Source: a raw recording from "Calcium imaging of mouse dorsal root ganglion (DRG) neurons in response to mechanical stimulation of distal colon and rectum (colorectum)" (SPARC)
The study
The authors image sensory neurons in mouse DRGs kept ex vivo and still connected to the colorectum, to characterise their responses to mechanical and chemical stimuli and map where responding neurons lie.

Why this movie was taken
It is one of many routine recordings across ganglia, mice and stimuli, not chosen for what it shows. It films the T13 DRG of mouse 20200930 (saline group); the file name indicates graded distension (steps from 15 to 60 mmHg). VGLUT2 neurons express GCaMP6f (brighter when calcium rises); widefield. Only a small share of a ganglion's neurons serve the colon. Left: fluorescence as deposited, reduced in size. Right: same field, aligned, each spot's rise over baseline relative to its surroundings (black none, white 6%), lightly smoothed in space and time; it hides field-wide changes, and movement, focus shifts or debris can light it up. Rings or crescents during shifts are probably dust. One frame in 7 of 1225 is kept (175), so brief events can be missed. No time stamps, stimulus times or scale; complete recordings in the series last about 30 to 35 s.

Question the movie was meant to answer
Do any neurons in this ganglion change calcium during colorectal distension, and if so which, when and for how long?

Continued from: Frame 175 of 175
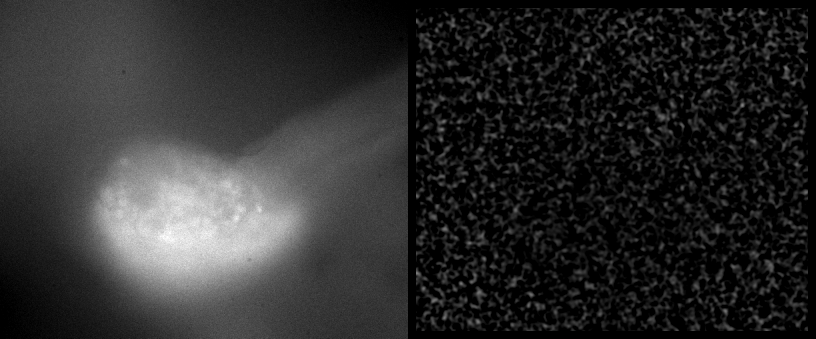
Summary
Distension-sensitive afferents carry spikes from the gut wall past their DRG somata, where voltage-gated channels admit calcium that GCaMP6f reports. Times assume the usual recording length (about 0.19 s per kept frame). The T13 neurons were mostly silent for almost 9 s. The second neuron, in the brightest cell group low in the central ganglion, then gave a weak first response (about 9 to 10 s, frames 46–53). A neighbour, called the first neuron, fired a brief burst (onset about 11 s, peak 12 s, frame 63), and the second neuron followed strongly within about a second (peak about 14 s, frame 72). The second stayed partly raised, rose again near 17 s (frame 89) and fell below 1% by about 19 s. A third, nerve-side neuron rose from about 16.5 s, peaked near 18 s, and gave small repeats until about 23 s. The second neuron then fired its longest bout, from about 22 s, on a plateau until about 26 s, recovering by about 29.5 s. A deeper source at the lower flank was probably active from about 16 to 23 s. Afterwards only weak events appeared.

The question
The movie answers this partly. Three focused neurons changed calcium, and perhaps a deeper source and a weak upper-flank cell. The first neuron stayed above the grain for about 3.5 s (frames 59–77), with a half-width of about 1.3 s. The second responded weakly for about 1.5 s (46–53), then for about 6 to 7 s (64–98), then for about 7.5 s (115–155). The third responded for about 3.5 s (86–104), with weaker repeats to frame 121. The upper-flank cell rose to only about 1.7% (158–166). Movement or focus is an unlikely cause of the three main responses: their onsets do not follow tissue shifts and sharpness was steady. A second recording of the same ganglion at another focal plane showed no comparable spots. Without pressure times, the movie cannot show that distension caused the rises.

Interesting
1. The timing resembles a pressure staircase. In two L6 distension recordings of this series, neurons respond in plateaus that begin about 31 kept frames apart and last about 25. Here strong onsets fall near frames 59–64, 86–88 and 115–118, about 28 apart, and the last plateau is about 30 frames long. A related protocol used 5 s steps of 15, 30, 45 and 60 mmHg (PMC6513768). I am moderately confident that these rises follow steps; the pressure trace would settle it.

2. The second neuron responded repeatedly at one site, from weak to sustained. That could be graded recruitment of one afferent by rising pressure, though its first, weak response fits the step spacing poorly. I am fairly confident that the site is the same, less so that it is one cell. Repeated ramps with single-unit recording would test it.

3. Two adjacent neurons fired strongly within about a second, while a distant one joined later and each had its own time course. This could be shared colonic input with different thresholds and adaptation, or chance; satellite-glial coupling is less likely, since in naive mice these glia were not time-locked to neuronal firing (PMC11024818). Confidence is low. Repeated distensions, colonic retrograde labelling and gap-junction block would separate these.

